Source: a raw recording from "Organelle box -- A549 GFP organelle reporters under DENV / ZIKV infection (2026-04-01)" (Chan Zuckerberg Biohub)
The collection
Live A549 human lung adenocarcinoma cells, each well carrying one GFP-tagged organelle marker, were imaged on a spinning-disk confocal as uninfected, Dengue-virus or Zika-virus wells, two replicate wells per condition. With this marker there are 17 Dengue, 17 Zika and 16 uninfected fields.

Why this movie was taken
It is one field of Dengue well C4, not chosen for what it shows, so it may be uneventful. Left panel: GFP-tagged EEA1, a marker for early endosomes, as the archive's maximum projection, which may not span the cells' whole depth (gamma 0.7; the brightest parts can saturate). Right panel: label-free phase of the same field, one plane. Scale 0.352 µm per pixel. There are four frames, at 0, 6, 12 and 18 h after the first. Filming began a few hours after virus was added; the exact delay and dose are not given. No channel reports which cells are infected. Cells can move, divide or detach unseen between frames. Bleaching, drift and focus are not corrected.

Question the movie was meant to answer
In a Dengue-virus well, do the EEA1 signal (its number, brightness and position of spots) and the cells' shape, number and arrangement change over 18 h, or stay the same?

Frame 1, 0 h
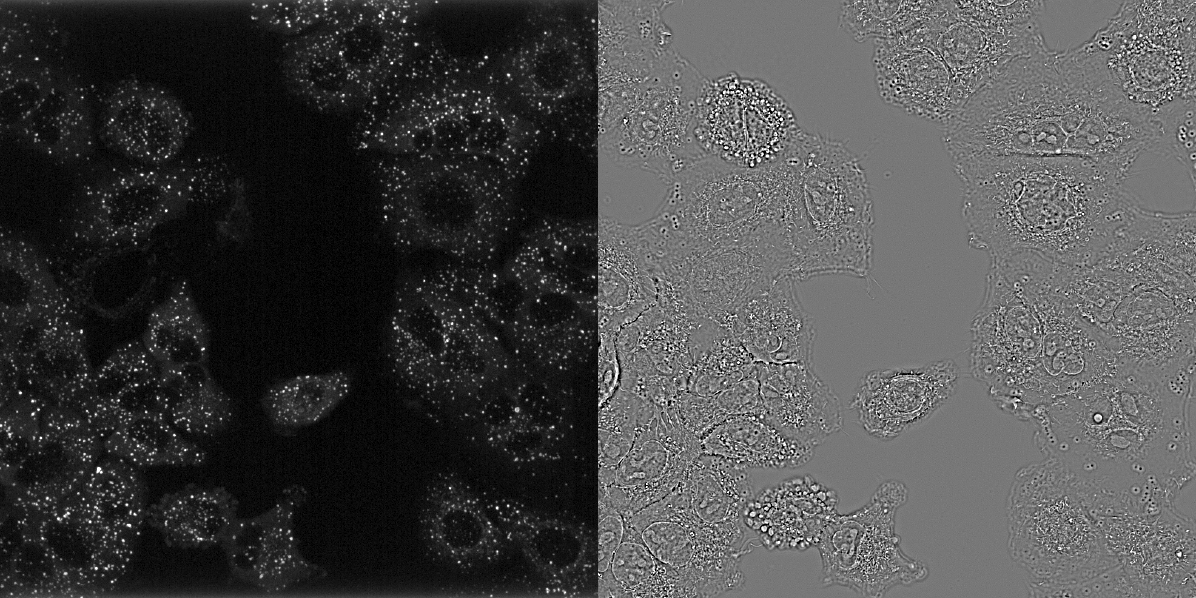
These A549 lung epithelial cells are sorting incoming cargo through many separate early endosomes. EEA1 is a tether: it binds Rab5 and the lipid PI3P on early endosomes and draws vesicles together for fusion, while an unbound pool stays in the cytosol. Here it marks discrete puncta through the cytoplasm, over a dim haze and around dark nuclei, with no single perinuclear cluster in most cells. Puncta number and brightness differ between neighbours, and at least two cells of the left island show almost no puncta, probably reflecting uneven expression of the tagged protein.

In other work, Dengue enters by clathrin-mediated endocytosis, passes through Rab5-positive endosomes and fuses mostly from late ones within about 17 minutes [PMC2592694], then replicates on ER membranes. Much of the first entry may therefore be over, and the movie mainly asks whether later infection remodels endosomes or harms cells. Nothing here shows which cells are infected.

The cells mostly lie flat in islands with broad lamellae, separated by open substrate. One rounded, granular cell in the upper left island has a central line in phase. EEA1 puncta fill that line between two dark, nucleus-sized zones, so it is probably binucleate, or two cells pressed together, rather than in metaphase. An upper right-island cell shows about four dark nuclear lobes. Another cell at the lower island's edge is covered in blebs yet keeps its puncta; it may be dying or re-spreading after division, which one frame cannot settle.

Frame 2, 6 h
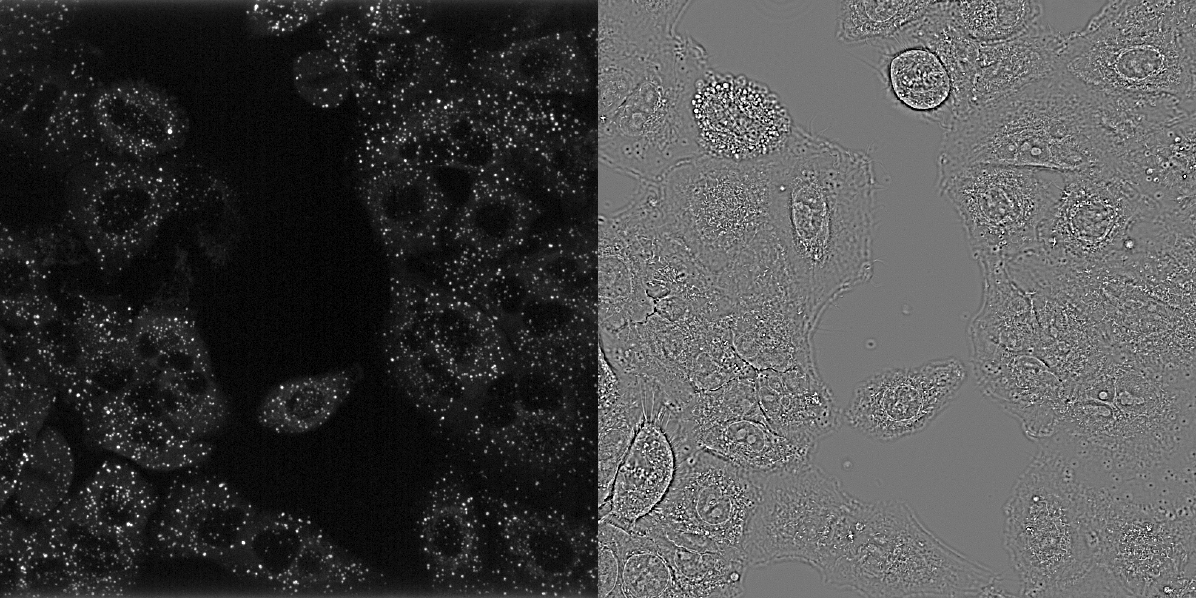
The early endosomes keep the same organisation while the cells go on spreading and dividing. EEA1 still marks separate puncta scattered around dark nuclei, at an unchanged density of about 64 per 1,000 µm² of cell, with no consistent swelling or perinuclear collapse, so these cells show no obvious endosomal response to virus yet.

Two newly rounded, smooth-edged cells, one by the upper island and one in the lower left, have no round nuclear hole. Instead a band about 4-6 µm wide crosses each cell, where the EEA1 haze falls by roughly half. That is what aligned chromosomes would exclude, so both are probably near metaphase. The upper cell keeps a few puncta, some bright and peripheral; the lower one has many small dim ones. In other cells early endosomes disperse at mitotic entry and Rab5-positive ones become fewer as mitosis proceeds [PMC4756281]. In the right island, two nuclei lie where one large cell sat, so it probably divided, although a neighbour could have moved in.

Flat cells with bright puncta now occupy the blebbing cell's place, favouring re-spreading over death, and their lamella reaches toward the right island. The granular cell stays round, its puncta ringing a dark centre large enough for one lobed nucleus or two.

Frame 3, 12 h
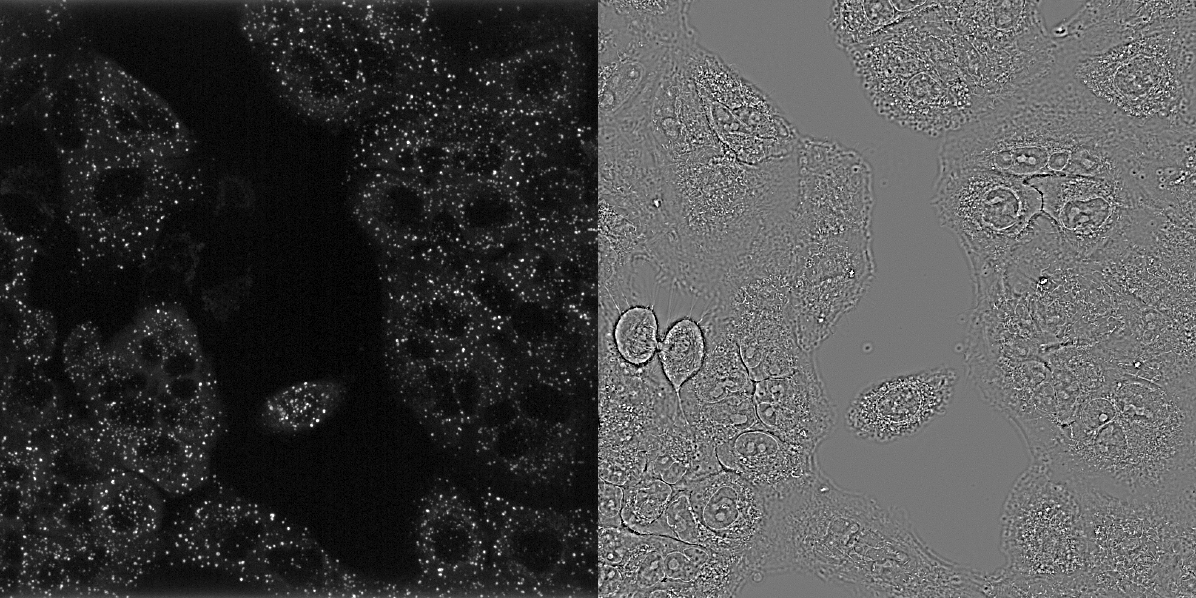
The culture keeps dividing and spreading while most cells hold their early endosomes as separate, scattered puncta. In the left island, two small rounded cells touch at a narrow point, most likely daughters in late cytokinesis. Both already carry many small EEA1 puncta, consistent with endosomes being shared between daughters.

Both smooth rounded cells from 6 h are gone, and flat, punctate cells occupy their places. That favours completed mitosis over death, though six-hour gaps prevent tracing lineages. The nearly unlabelled cell at the left island's free edge has probably divided too: where one elongated nucleus lay, two dim caps of signal now sit almost 40 µm apart, and neither has gained puncta. The granular rounded cell has flattened into a wedge at the island's edge, still granular, with two dark nuclear zones again side by side. At the lower edge of the field a lamella now bridges the gap to the right island.

The lone cell between the islands changes mainly in its endosomes. Its footprint only returns to the 0 h size (about 740 µm², after 850 at 6 h), but its puncta become about 1.4-fold brighter and some bright ones now lie over the nucleus. It may have thickened, stacking endosomes in the projection, or drawn more EEA1 onto them; stress or infection could each do this. One cell is not a Dengue signature, and across the field puncta brightness and clustering hold steady.

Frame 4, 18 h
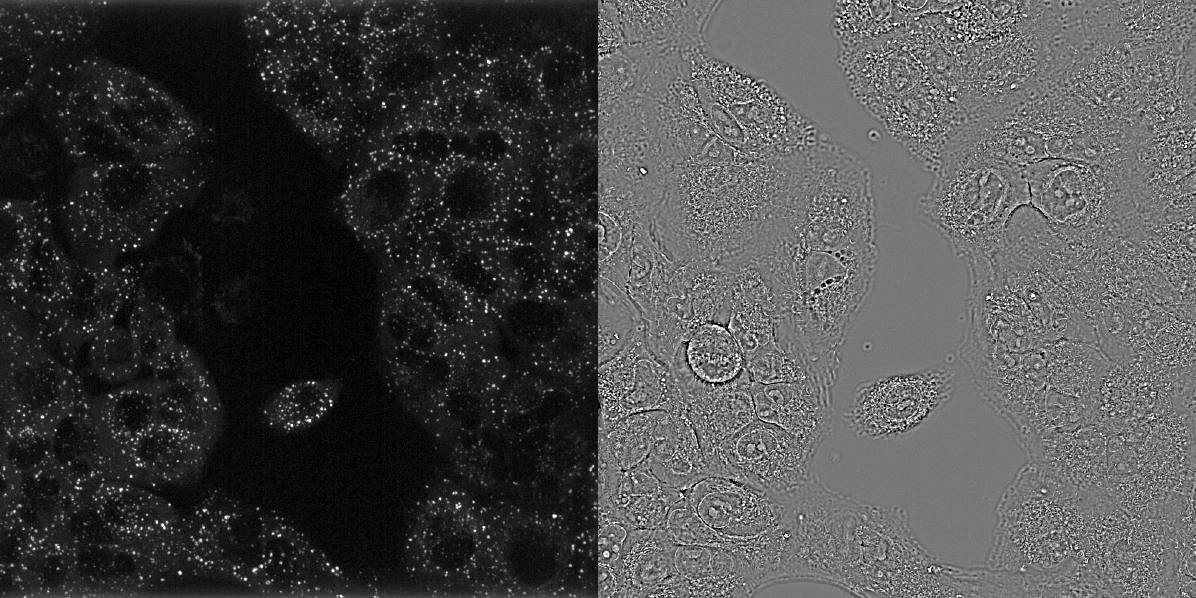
The culture ends the 18 h still growing, with early endosomes organised much as at the start. Cells now cover about 85% of the field, against 75% at 0 h, and EEA1 still marks separate puncta around dark nuclei at nearly the same density, without consistent enlargement or perinuclear collapse. The two late-cytokinesis cells are gone, and flat cells with many puncta lie in that area, so they probably re-spread. Nearby, another cell is rounded, with a dim centre and a band of texture across its middle in phase. That resembles the earlier mitoses, but its chromosomes are not resolved and its outcome is unseen.

The lone cell keeps its footprint and its bright puncta, with a partly reopened nuclear gap. Its haze is dimmer than at 0 h, so more of its EEA1 may now be on membranes. It has not divided or died, which weakens stress severe enough to kill it but says nothing about infection.

The nearly unlabelled cell's place now shows two nuclei close together, each with its dim cap on the far side, supporting a division. Coarse dark granules have lined up along the nuclear edges, perhaps lipid droplets or vacuoles; the weak EEA1 cannot identify them.

This field shows no widespread endosomal change or cell loss. Infection may be sparse, early or invisible to EEA1; an infection marker is needed to tell.

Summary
These A549 cells keep an early-endosome network working while they spread and divide. EEA1 binds Rab5 and PI3P and tethers incoming vesicles for fusion, so its puncta mark sorting endosomes and the haze is probably mostly unbound protein. From 0 to 18 h, most cells hold separate puncta around dark nuclei. Smooth rounded cells come and go: two at 6 h, each crossed by a band that excludes the EEA1 haze, as a metaphase plate would; a touching pair with many puncta at 12 h; and another with a dim centre at 18 h. By the next frame, flat punctate cells lie where the earlier ones were. This fits division followed by re-spreading with endosomes shared out, although six-hour gaps hide the lineages. A nearly unlabelled cell probably also divides between 6 and 12 h, and neither half gains puncta. The blebbing cell's place holds flat cells by 6 h, and the granular rounded cell flattens into a wedge by 12 h, so re-spreading is likelier than death. The lone cell is the lasting exception: its puncta are about 1.4-1.5-fold brighter at 12 and 18 h than before.

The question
Partly answered. EEA1 puncta stay at 62-65 per 1,000 µm² of cell at all four times, so their total rises only about 9% as cells spread, and neither their typical brightness, size nor clustering changes across the field. Cell cover rises from about 75 to 85%, without evident widespread loss, and a lamella joins the islands at the lower edge by 12 h. Two uninfected fields filled further (68 to 96% and 63 to 94%) and their puncta density rose (57 to 75 and 64 to 73), but another field of this Dengue well reached 90% and one of the other Dengue well 95%. So slower filling here cannot be assigned to virus from so few fields. Individual cells change: rounding ones (6, 12, 18 h) and the lone cell (12, 18 h). The movie cannot say whether Dengue causes or spares any of this, because infected cells are unmarked, and a stable average could hide a few infected cells. The projection and focus limit fine claims about brightness.

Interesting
1. Rounded cells come in two kinds. The smooth ones at 6 h have a plate-like gap in the EEA1 haze, whereas the granular one at 0 and 6 h keeps its puncta around dark nuclear space and stays round. The first are probably mitotic (fairly high confidence). The second is probably an interphase cell with two nuclei, or two cells pressed together, since paired nuclear zones show at 0, 12 and 18 h (moderate confidence). DNA and membrane dyes with imaging every few minutes would test this.

2. An upper right-island cell shows about four dark nuclear lobes at 0 h and still about four at 18 h, without a clear border between them. It could have one lobed nucleus, be multinucleate from failed cytokinesis, or be overlapping cells (low confidence), but the state precedes filming and does not progress. Membrane and DNA labels with z-stacks would separate these; comparing frequency with uninfected wells would test a viral link.

3. The place of the nearly unlabelled cell gains coarse granules along its nuclear edges by 18 h. Lipid droplets, vacuoles or stress are possible. In other work Dengue lowers lipid-droplet volume through lipophagy [PMC7662613], so added droplets would not be an obvious viral sign (low confidence, one place). BODIPY and LAMP1 staining with NS3 or dsRNA would test this.

